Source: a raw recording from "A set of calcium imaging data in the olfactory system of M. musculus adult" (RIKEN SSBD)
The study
In vivo two-photon GCaMP imaging of the adult mouse olfactory system, from sensory neurons and their axon terminals to mitral/tufted (M/T) cells, made to compare activity during nasal airflow (natural breathing, artificial sniffing or continuous flow) and during odors at several dilutions.

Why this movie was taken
It is one of many recordings, an amyl acetate trial (1:100, read from the file name) in a living, tracheotomized mouse, with artificial sniffing at one cycle per 0.6 s (inferred). GCaMP3 reports calcium in M/T cells, probably dendrites in glomeruli (inferred). Both panels show the same 509 x 509 µm field. Left: fluorescence in gray. Right: dF/F against the mean of 48-53 s; black no change, red +30%, yellow +80%, white +150% or more, blue -25%, cyan -50%. There are 88 frames, 0.429 s apart, from 39.9 to 77.3 s of an 81 s recording. Stimulus times were not recorded; odor onset at about 55 s is inferred from other trials of the series, and odor offset is unknown. Frames are 3-frame running means, the dF/F is blurred by 4 µm, and motion and bleaching are uncorrected. Single sniffs cannot be resolved; fast flicker or banding may be aliasing.

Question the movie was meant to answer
Does M/T cell calcium change during the odor trial, and if so where, when and in which direction?

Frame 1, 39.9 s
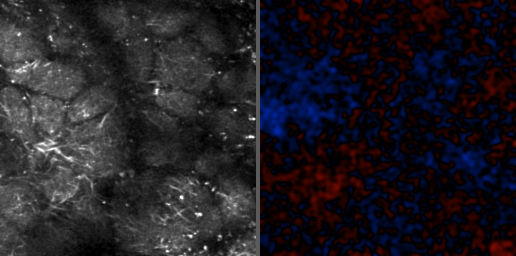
The tissue is probably the glomerular layer of the olfactory bulb, where mitral and tufted cells spread their apical dendrites into tufts. Rounded territories about 50-120 µm across, separated by thin dim borders and crossed by bright fibres, fit glomeruli packed with GCaMP3-filled dendrites; the broad dark band between two groups of them may be an overlying blood vessel. From other work, each glomerulus collects axons from sensory neurons expressing one odorant receptor. Their glutamate excites the M/T tufts directly and through external tufted cells, while periglomerular and short-axon cells provide inhibition within and between glomeruli. M/T calcium can therefore rise or fall. Airflow alone can also drive the circuit: in rats, nasal airflow without odor gave some M/T cells a respiratory rhythm, attributed to receptor neuron mechanosensitivity (PMC3027679).

The trial asks which glomeruli amyl acetate excites or suppresses on top of that airflow-driven activity. This frame precedes the inferred odor onset by about 15 s. M/T calcium is uneven but close to the reference level: a group of adjacent glomeruli sits about 5-10% below it, while a small rounded glomerulus just beyond the bright fibre crossing, and the tissue around it, sits about 5% above. These patches are coherent over whole glomeruli, unlike the fine speckle of noise, so they probably reflect ongoing or sniff-coupled activity, although aliasing or slow drift could contribute.

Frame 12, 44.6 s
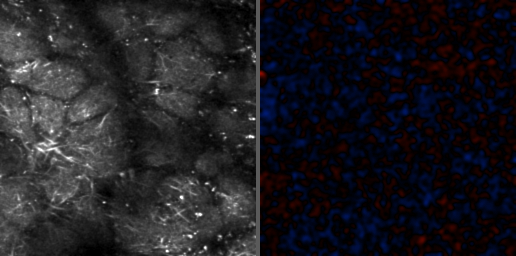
M/T cells remain at their pre-odor baseline, with no sustained rise or fall in calcium. The low calcium in the adjacent glomeruli, seen at the start, has largely dissipated within about a second; only faint, patchy dips return later. The small rounded glomerulus beyond the fibre crossing stays weakly and intermittently above reference, up to about +5-7%, before fading by 44.6 s. Near 43.8 s, a small oval glomerulus across the dark band brightens slightly, and it too is back at reference by 44.6 s. Such brief changes, all modest, argue against slow drift or bleaching as the main cause of the first pattern.

The tufts are probably receiving weak, fluctuating excitation and inhibition from airflow-driven sensory axons and local interneurons. However, sampling a 0.6 s sniff every 0.43 s can turn a regular rhythm into slower apparent waxing and waning, so these patches cannot be timed to individual sniffs. The glomerular outlines and dendrites hold their positions, making large tissue movement unlikely. An odor response would have to exceed this baseline flicker and persist.

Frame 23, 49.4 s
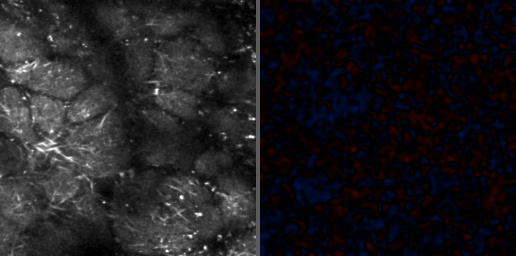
M/T tufts are still fluctuating around their airflow baseline, before the inferred odor onset, and individual glomeruli now go their own way. Around 46.3 s, calcium dips modestly in the glomerulus beside the dark band and in the adjoining fibre-rich region. Meanwhile a small rounded glomerulus just beyond the bright fibre crossing rises, is clearest near 47.6 s, and is back to reference by 48.5 s, then slightly below it. Another glomerulus, at the edge of the field, is low at 47.6 s and recovers equally fast.

Because these opposite changes respect glomerular outlines, they probably reflect shared receptor input to each glomerulus's tufts, balanced against local inhibition, rather than whole-field brightness or movement. The faint, broad rise at 48.5 s is less specific. Whether these swings are spontaneous or aliased sniff rhythm remains open. The present quiet is partly built in, since this frame falls within the reference window.

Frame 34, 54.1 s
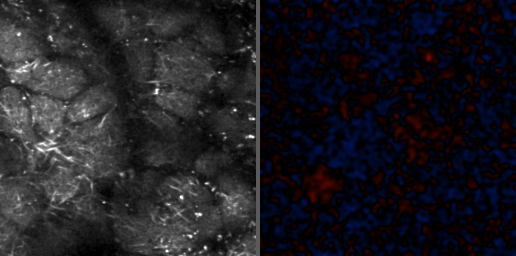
M/T cells are mostly still at airflow baseline, but the small rounded glomerulus beyond the bright fibre crossing is active again. Its dendrites were slightly below reference at 49.4 s, rose modestly by 53.2 s and are still up at 54.1 s. Because the same glomerulus rose near 47.6 s, its tufts probably receive intermittent bursts of shared receptor-axon or external tufted cell excitation. An odor response starting before the inferred 55 s onset cannot be excluded.

Just before this, at 51.9-52.4 s, a compact structure with a short process brightens at that glomerulus's edge and is gone by 53.2 s. Its shape suggests a single cell, possibly an external tufted cell; whether it helped excite the glomerulus is a guess.

At 54.1 s the neighbouring fibre-rich region dips faintly while a dim area across the dark band rises. Local inhibition could explain the dip, but both changes are within earlier flicker, and no broad odor response is evident.

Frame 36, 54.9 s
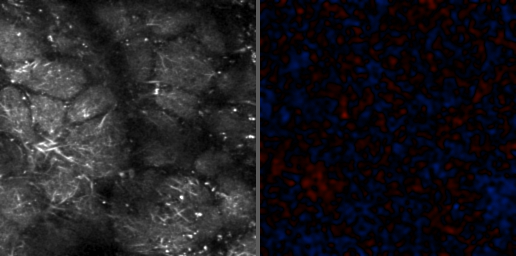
M/T cells are still at airflow baseline on reaching the inferred odor onset, with no broad amyl acetate response yet. The small rounded glomerulus beyond the fibre crossing stays active through 54.5 s but is weaker and patchier by 54.9 s, so its tufts are probably ending another brief bout of excitation rather than starting an odor response.

The other changes are short. The fibre-rich region's dip is gone by 54.5 s, and the rise across the dark band fades by 54.9 s, which supports reading both as flicker. The oval glomerulus beside the band rises faintly at 54.5 s; by 54.9 s mainly a thin streak remains, perhaps one dendrite still holding calcium, although slight movement of a bright fibre could mimic it. A glomerulus at the far edge of the field dips modestly by 54.9 s. Inhibition or reduced receptor input could lower its calcium, but it would need to persist to count as odor suppression.

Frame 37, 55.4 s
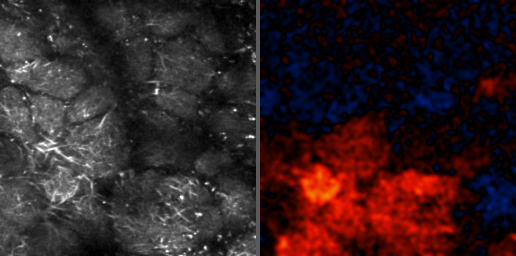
M/T cells have begun a strong, regional calcium rise, very probably the amyl acetate response, in step with the inferred onset near 55 s. Calcium jumps within about one frame. It is highest in the small rounded glomerulus beyond the fibre crossing, at about +40% on average and +50% in places, well above its earlier bouts. The large fibre-filled glomerulus across from it reaches about +20% and the tissue between and below +20-30%, while the fibre-rich region rises less, to about +12%. Averaging over three frames blurs the start and probably understates the first peak.

The dendrites stay in place and the weaker edge follows glomerular borders, so movement is unlikely. Amyl acetate probably activates several receptor types, whose axons release glutamate onto these tufts. External tufted cells may add to it, although blocking multisynaptic excitation in vivo only modestly reduced odor-evoked glutamate on M/T dendrites (PMC8578712); out-of-focus dendrites may add the diffuse part.

The glomeruli above stay near or slightly below baseline, apart from one small patch that rises. The far-edge glomerulus remains low, as at 54.9 s. Lateral inhibition could explain these dips, but they are only about 5% deep, within the earlier flicker.

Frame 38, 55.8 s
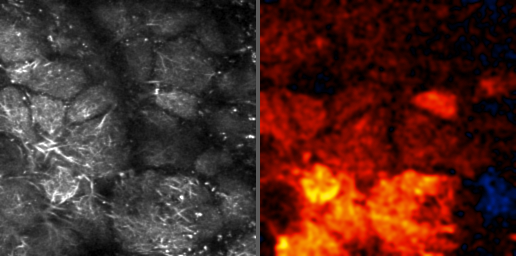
The amyl acetate response strengthens on the averaged signal and more M/T tufts join. Calcium in the small rounded glomerulus reaches about +65%, with parts above +80%, and the large fibre-filled glomerulus climbs to about +40% and the tissue between them to about +50%, probably on receptor-axon glutamate with some external tufted cell drive. A single abrupt jump would also climb this way under three-frame averaging, so the rise does not by itself show growing drive.

A small oval glomerulus across the dark band switches from slightly below reference to about +30%, filling its own outline. Its receptors may be less sensitive, or excitation may have overcome early inhibition. However, line-by-line scanning can delay part of the field by up to one frame, and in a repeat trial of the same field this glomerulus rose in the first frame with the others, so its lateness here is probably a matter of scan and sniff timing. The adjoining glomeruli also rise weakly, so their earlier dips no longer support lasting lateral inhibition.

Selectivity remains: a dim territory beside the strongest responder stays near reference, arguing against spreading glow, while the far-edge glomerulus stays shallowly low, at about -5 to -7%, too little to establish inhibition.

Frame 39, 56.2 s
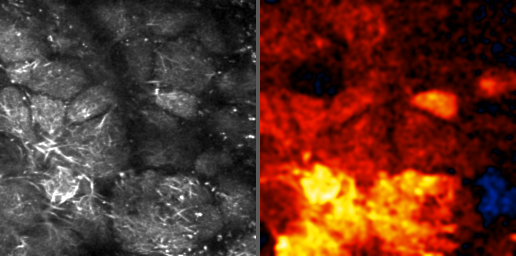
The amyl acetate response keeps climbing on the averaged signal, and strongly driven M/T tufts now stand out further from their neighbours. Calcium in the small rounded glomerulus goes from about +65% to about +100%, with parts near +125%, and fibres at its border brighten with it, so excitation probably reaches dendrites entering the tuft. Repeated sniffs may be adding glutamate faster than calcium is cleared, but the even steps of this climb are also what three-frame averaging makes of one abrupt jump, so buildup is not shown. The large fibre-filled glomerulus rises unevenly: about +55% in its dimmer part facing the strongest responder but only about +30% among its bright fibres, perhaps because its dendrites differ in input or depth, or because more than one glomerulus overlaps there.

The small oval glomerulus across the dark band reaches about +50%, and the cluster beyond the fibre crossing strengthens weakly to about +25%. The broad glomerulus next to that cluster stays at reference, so recruitment is still selective. The far-edge glomerulus remains low, but only by about 5-10%, a weak sign of inhibition or reduced input. The dim territory beside the strongest responder now rises slightly, which weakens my earlier argument against spreading glow there.

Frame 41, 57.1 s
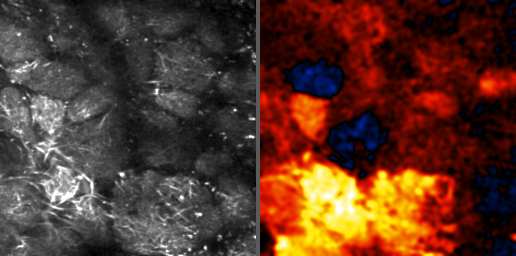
The odor response is beginning to split: some M/T tufts stay excited while others lose their early excitation and slip below reference. Calcium in the fibre-rich region falls from about +20% through +5% at 56.7 s to just below reference by 57.1 s, with only patches near -10%. The broad glomerulus beyond the cluster, which was never clearly excited, sinks to about -5%. Between them, a wedge-shaped glomerulus climbs to about +45% within its own borders. Opposite changes in neighbouring glomeruli, with their outlines in place, argue against movement or bleaching. Delayed GABA release from periglomerular and short-axon cell circuits probably overrides the early excitation, though loss of airflow-driven input could also lower calcium.

The strongest responder rises to about +115%, but the tissue beside it now overtakes it at about +130%; the large fibre-filled glomerulus rises only slightly. The small oval glomerulus across the dark band drops from about +50% to about +25%, and the oval one beside the band fades to about +10%, so their excitation is brief or sniff-modulated. The far-edge dip becomes shallower, weakening my case for inhibition there.

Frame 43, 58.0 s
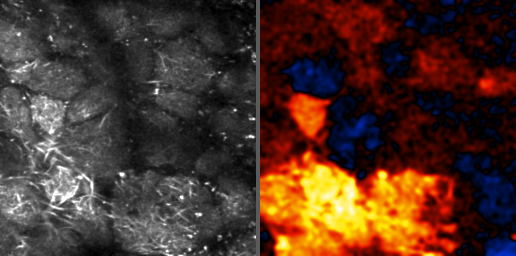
The odor response is narrowing: strongly driven M/T tufts stay excited while weakly driven ones lose their calcium signal. The small oval glomerulus across the dark band falls from about +25% to near reference by 57.5 s and slightly below it by 58.0 s. The oval one beside the band returns to reference, and a dim neighbouring territory across the band dips shallowly. Glomerular inhibition probably outlasts weak receptor input here, although adaptation of the receptor neurons or sniff aliasing could also contribute.

The clearest suppression is in a territory at the field corner beyond the far-edge glomerulus, whose calcium drops from near reference at 57.1 s to about -12%. The broad glomerulus holds near -6%, shallow but now present for at least two sniff cycles. The fibre-rich region sits only about 3% low, patchily, so its early excitation is lost without clear suppression. The far-edge dip is near -5%, within the earlier flicker.

The wedge-shaped glomerulus holds near +45%, and the two strongest responders stay high, with slight fading in places. The glomerulus at their outer flank still climbs, to about +60%, perhaps through slower recruitment, so the response is not simply decaying.

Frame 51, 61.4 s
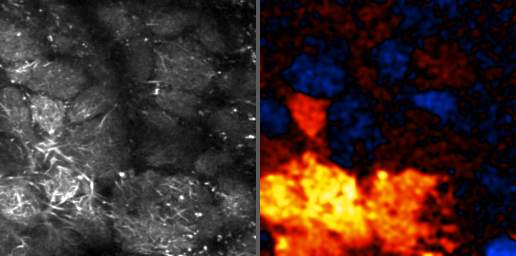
The M/T tufts are settling into a sustained pattern, with strong excitation in a few glomeruli and suppression in several others. The small oval glomerulus across the dark band, excited to about +50% early in the odor response, deepens from just below reference to about -10% by 59.7 s and stays there. Its response is therefore biphasic, and more than a second of steady suppression across several frames makes sniff aliasing an unlikely explanation. Periglomerular and short-axon inhibition of the tufts is probably outweighing weak receptor drive, though adapting receptor neurons could contribute; in other work, M/T suppression persisted when presynaptic inhibition of receptor terminals was blocked (PMC8578712). The field-corner territory is the most suppressed, reaching about -16% by 58.8 s and holding. The broad glomerulus and the dim territory across the band hold near -7%.

Weak excitation elsewhere is lost: the small edge patch beyond the oval fades by 60.1 s. The wedge-shaped glomerulus eases to about +27% and the large fibre-filled one declines to about +45%, perhaps through adaptation. The strongest responder eases to about +85% and the tissue beside it stays above +100%, while the outer-flank neighbour rises to about +70-75%, which uniform bleaching cannot explain. The fibre-rich region is back within a few percent of reference.

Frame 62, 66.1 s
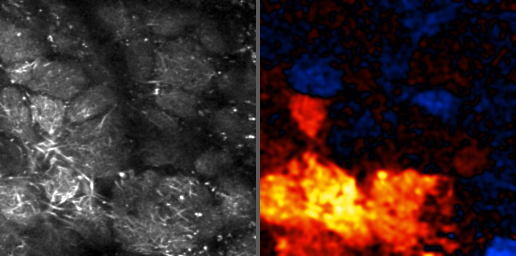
The odor response is now a plateau: the same M/T tufts stay excited some 11 s after the inferred onset. GCaMP3 signals normally decay within about a second or two after input stops, so receptor axons and local excitation are probably still driving these tufts, and no odor offset is apparent. The wedge-shaped glomerulus holds near +25%, suggesting its early adaptation has levelled off. The strongest responder fades slightly to about +75%, while its outer-flank neighbour loses some of its late gain, to about +60%, perhaps through adaptation.

Suppression is mostly lasting. Calcium stays near -16% in the field-corner territory, -10% in the small oval glomerulus across the dark band and -7% in the broad one, favouring sustained inhibition or reduced receptor input. A dim territory at another edge of the field sinks slowly to about -6%. The far-edge glomerulus is only about 4% low, too shallow to call. The dim territory across the band recovers from about -7% to -4%, so inhibition there may be weakening, and the fibre-rich region is at reference. A small round glomerulus beyond the large fibre-filled one has sat about 5-10% above reference since about 64.4 s, possibly weak recruitment.

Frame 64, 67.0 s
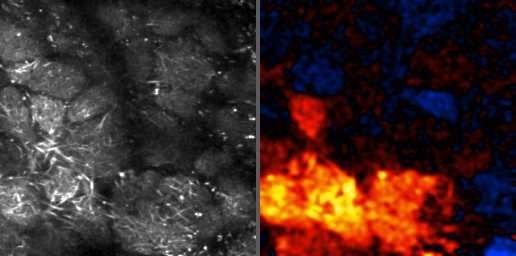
The odor response stays on its plateau: no M/T tufts change sides over this second, so receptor drive and local inhibition are probably still near balance, with no clear sign of odor offset. The strongest responder slips from about +77% to +64%, a little below its recent range, and the tissue beside it from about +105% to +90%; weaker drive or aliasing of the sniff rhythm could do this. The outer-flank neighbour stays near +60-65%, and the wedge-shaped glomerulus holds near +25%.

The suppressed tufts also hold. The field-corner territory stays near -16% and the small oval glomerulus across the dark band near -10%, while the broad glomerulus moves only from about -7% to -5%, within the earlier flicker, so no release from inhibition is evident. The far-edge glomerulus remains about 5% low. The small round glomerulus keeps its faint rise, near +7%, so this is probably weak sustained drive rather than flicker.

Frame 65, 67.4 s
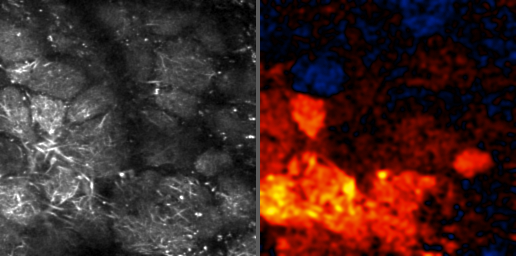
The M/T network breaks out of its plateau, with excited and suppressed tufts changing together within about one frame. The small round glomerulus beyond the large fibre-filled one jumps from about +7% to about +30%, filling its own outline. The small oval glomerulus across the dark band, the far-edge one and the field-corner territory lose their suppression; the corner changes most, from about -16% to -3%. The strongest responder falls to about +45% and the large fibre-filled glomerulus from about +40% to +28%. The wedge-shaped glomerulus gains calcium instead, from about +25% to +36%, as does its neighbour, from reference to about +18%.

This opposite shift may be the first sign of odor offset: receptor drive would fall, and release from inhibition could let some tufts recover or rebound. A changed sniff or odor flow could do the same, and one averaged frame cannot decide. Release is not universal, because the broad glomerulus stays near -6%.

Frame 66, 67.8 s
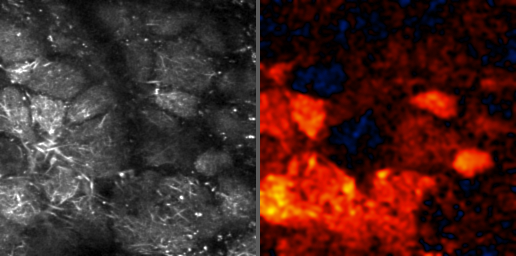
The M/T tufts of the small oval glomerulus across the dark band swing from suppression to excitation: their calcium, near reference at 67.4 s, reaches about +30-40% and fills the glomerular outline. The small round glomerulus also climbs further, to about +40-45%, so both rises outlast one frame. A dim territory at the edge of the field, still about 6% low at 67.4 s, returns to reference, and the field-corner territory stays free of suppression.

This strengthens the case for odor offset. The oval glomerulus may be rebounding as inhibition lifts. Alternatively, as it was also excited at onset, falling odor may be passing back through a concentration that excites it more than it inhibits it; about half of M/T glomeruli in other work rose and then fell as concentration increased (PMC11908152). A changed airflow remains possible.

The strongest responder and large fibre-filled glomerulus weaken further, to about +30% and +23%, but the wedge-shaped one keeps its new gain near +37% and its neighbour reaches about +25%, so receptor drive has not simply stopped. The fibre-rich region slips back from about +5% to reference, and the broad glomerulus is nearly at reference too, so its shallow suppression is lifting.

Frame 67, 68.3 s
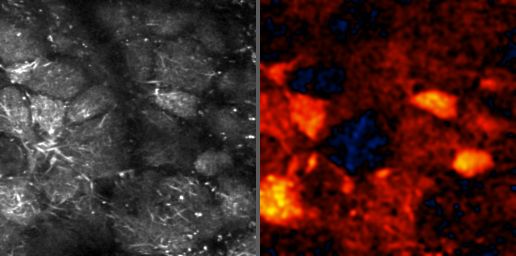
The M/T network now looks very much like it is responding to odor offset: receptor drive collapses in some glomeruli while others keep rebounding. The small rounded glomerulus beyond the fibre crossing, the strongest responder early on, completes a fall from about +65% at 67.0 s through +30% to about +6%, and the tissue beside it drops with it; the large fibre-filled glomerulus falls to about +17%. So quick a loss suggests that glutamate input has stopped, perhaps with inhibition still active. Compact spots at their borders stay bright, possibly somata or thick dendrites that clear calcium more slowly.

The fibre-rich region begins to dip, about 3% below reference with patches near -8%, perhaps because inhibition, no longer opposed by receptor excitation, outlasts the drive. The broad glomerulus is back at reference.

Across the dark band, the small oval and round glomeruli climb to about +50%, so their off-responses are sustained and growing; OFF-type M/T responses to falling concentration are known from other work (PMC6397952). A dim territory nearby, suppressed during odor, now reaches about +14%. The outer-flank glomerulus stays near +60% and the wedge-shaped one near +36%, perhaps because lingering odor still drives more sensitive receptors; a changed airflow is not excluded.

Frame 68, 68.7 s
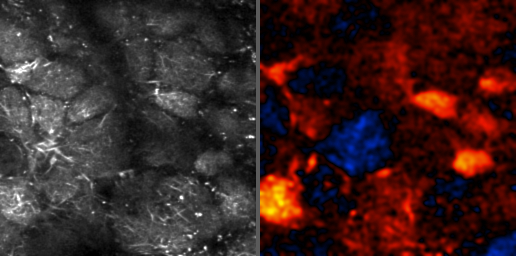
The apparent offset response reaches the M/T tufts that had held on. Calcium in the wedge-shaped glomerulus falls from about +36% to +12%, and its neighbour on the side away from the fibre-rich region swings from about +22% to -4%. The wedge had gained calcium after 67.0 s before this fall, so it behaves more like a brief off-response followed by loss of drive than like tufts held up by lingering odor. The outer-flank glomerulus stays near +55%, so persistent drive or slow calcium clearance remains plausible there.

Suppression in the fibre-rich region deepens to about -10% and now fills its outline, and the field-corner territory, briefly at reference, falls back to about -10%. The earlier strongest responder slips patchily to just below reference. Tufts undershooting after losing excitation suggest that periglomerular and short-axon inhibition outlasts receptor input, although reduced airflow drive could do the same. Border spots still stay bright.

Across the dark band, the small oval and round glomeruli stop climbing but remain near +40-45%, while a small patch at the field edge strengthens to about +30%, perhaps joining the off-response.

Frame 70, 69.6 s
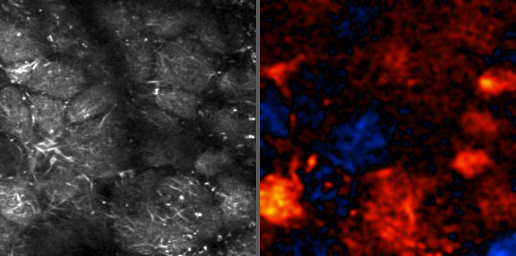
The off-response is breaking up glomerulus by glomerulus. The M/T tufts of the small oval glomerulus across the dark band fall from about +40% to +17% by 69.1 s and to near reference by 69.6 s. Their rebound therefore lasted little over a second, fitting either brief post-inhibitory excitation or falling odor passing through an excitatory concentration. The small round glomerulus declines later and less, to about +30%, while the edge patch climbs to about +35-40% and the far-edge glomerulus, slightly low during odor, rises to about +10%. Such different timing probably reflects differences in receptor sensitivity or local inhibition.

The wedge-shaped glomerulus completes its collapse, slipping from about +12% to just below reference, and its neighbour deepens slightly to about -7%. The field-corner territory deepens to about -13%. The fibre-rich region remains low but becomes slightly shallower and patchier, near -7%, so inhibition may be starting to ease; the broad glomerulus is at reference.

The large fibre-filled glomerulus regains a little calcium, from about +15% to +20%, so its earlier fall was not a final loss of drive. Residual odor, rebound or returning airflow input could explain this. The outer-flank glomerulus fades from about +55% to +47%.

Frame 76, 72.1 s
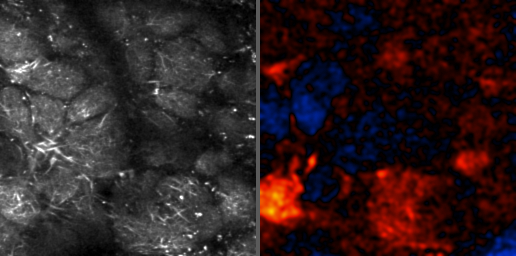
The M/T network is now relaxing slowly after the apparent odor offset, but inhibition is not fading everywhere. Calcium in the wedge-shaped glomerulus, just below reference at 69.6 s, sinks to about -8% by 70.9 s and stays there, so its collapse was not yet complete; its neighbour stays equally low. The field-corner territory deepens to about -17% near 70.4-70.9 s before easing to about -11%. Meanwhile, suppression in the fibre-rich region thins to faint patches, and the broad glomerulus dips only about 3%, within flicker. Periglomerular and short-axon inhibition probably outlasts receptor input by a different amount in each glomerulus, though weaker airflow drive could contribute.

The off-responses also fade: the edge patch falls from about +35-40% to about +10%, and the small round glomerulus more slowly, from about +30% to +20%. The dim territory across the band keeps a weak rise of about 10-15%.

The outer-flank glomerulus stays clearly excited, near +42%, and the large fibre-filled one eases to about +15%. Several seconds after the apparent offset, slow GCaMP3 decay alone is unlikely to explain this, since the early strongest responder lost its signal within about a second; residual odor or persistent local excitation probably sustains their tufts.

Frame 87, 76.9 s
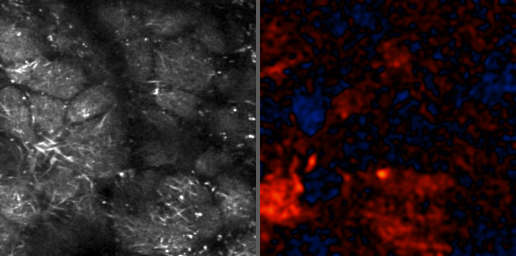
The M/T network is drifting back toward its airflow baseline, and the last strong excitation is finally giving way. Calcium in the outer-flank glomerulus, still about +45% near 73 s, falls to about +25%, while the large fibre-filled one thins to about +11%. So gradual a decline fits washout of residual odor or fading local excitation. Off-responses end too: the small round glomerulus is within about 7% of reference by 76 s, and the edge patch slips to about -5%.

Inhibition lifts unevenly. The fibre-rich region is at reference by about 73 s and the field-corner territory by about 74.5 s, the wedge's neighbour only by 76.9 s, and the wedge stays near -6%. Beside it, the oval glomerulus by the dark band climbs from 73.9 s to about +15%, with parts near +25%, then wanes, perhaps a late rebound or airflow-driven bout.

A compact border spot on the large glomerulus, bright throughout the odor response, rises again from about +40% to +55% while its neighbours fade. Slow clearance, my earlier explanation, cannot produce that rise; as the spot keeps its position to within about a micrometre, one active cell is more likely than tissue movement, though a shift in depth is not excluded.

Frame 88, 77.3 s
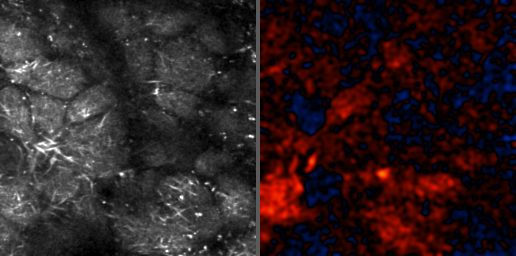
The M/T network ends the movie close to its airflow baseline but not fully reset, and little changes over this last step. Calcium in the oval glomerulus by the dark band, which had waned by 76.9 s, edges up again from about +8% to +12% within its own outline. So small a step is within the baseline flicker, so it cannot decide between intermittent airflow-driven bouts and the single late rebound I suggested. Beside it, the wedge-shaped glomerulus becomes slightly shallower, from about -6% to -4%, and its neighbour and the broad glomerulus rise a few percent above reference, so remaining inhibition may be lifting.

The outer-flank glomerulus stays near +25% and the large fibre-filled one near +10%, so residual odor or local excitation probably still supports their tufts. The early strongest responder remains about 3% below reference, while compact spots at its border and the large glomerulus's stay bright, near +45-55%. Recovery about 9 s after the apparent offset thus remains glomerulus-specific, with weak excitation and slight suppression outlasting the odor in different tufts.

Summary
In the olfactory bulb, mitral and tufted (M/T) dendrites pool receptor-specific sensory input within glomeruli, where external tufted cells can add excitation, modestly in one in vivo test (PMC8578712), and local interneurons oppose it. GCaMP3 here reports only the net calcium result.

From 39.9 to 54.9 s, M/T calcium fluctuated by less than about 10%, glomerulus by glomerulus. At 55.4 s, it jumped in a neighbouring group and reached about +100% in the strongest responder by 56.2 s, a climb that averaging may stretch from one abrupt jump. By 57.1-58.0 s, weakly excited glomeruli had lost their calcium and some fell below reference while the wedge-shaped one rose to about +45%, leaving a mosaic of strong excitation and shallow suppression that lasted until about 67 s.

From 67.4 s, the pattern reorganised, probably at odor offset. Two glomeruli across the dark band rose to about +50%, the strongest responder collapsed by 68.3 s, and the wedge, after a brief gain, followed at 68.7 s. Recovery was uneven: at 77.3 s, the outer-flank and large fibre-filled glomeruli were still raised (about +25% and +10%) and the wedge slightly low.

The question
Yes, M/T calcium changes, in both directions. It rises mainly in the strongest responder and the tissue beside it, its outer-flank neighbour, the large fibre-filled glomerulus and the wedge (55.4-67.0 s). It falls, much less, in a field-corner territory (about -16%), the small oval glomerulus (-10%) and the broad one (-7%) between about 58 and 67 s. The fibre-rich region is clearly suppressed only after the apparent offset (-10% near 69 s). Off-type rises appear from 67.4 s. Glomerular borders, opposite signs, stable position and changes beyond the pre-odor flicker make movement or bleaching unlikely.

The movie answers where and in which direction clearly, but when only partly, and attribution to odor only partly. Two repeat trials of the same field show nearly the same map and timing, so the response is locked to the trial's stimulus. However, stimulus times are inferred, sniffs are unresolved, and without a blank a change of airflow cannot be excluded.

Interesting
1. The small oval glomerulus is excited, suppressed, then excited again (55.8-57.1, 59.7-67.0 and 67.8-69.1 s). This could be inhibition followed by rebound, or a concentration passing twice through an excitatory range, as non-monotonic M/T glomeruli would allow (PMC11908152). The sequence recurs in both repeat trials and is firm; its cause is not. Measured odor timing, a dilution series and GABA receptor block would separate these.

2. Neighbouring glomeruli lose excitation at different times: the strongest responder by 68.3 s, the wedge at 68.7-69.6 s after a brief gain, and the outer-flank one only gradually, from about 69 s to beyond 77 s. Receptor affinity, odor washout or local recurrent excitation could set this. The order recurs in the repeats, apart from one-frame differences. Imaging receptor terminals and M/T tufts together, with faster scanning, would locate the delay.

3. A compact spot at the large glomerulus's border rises again from about +40% to +55% by 76.9 s while nearby tufts fade. It may be one cell with its own drive. The same late rise in both repeats and its stable position make chance movement less likely, so confidence is moderate. Volume imaging and a cell-type label would test this.

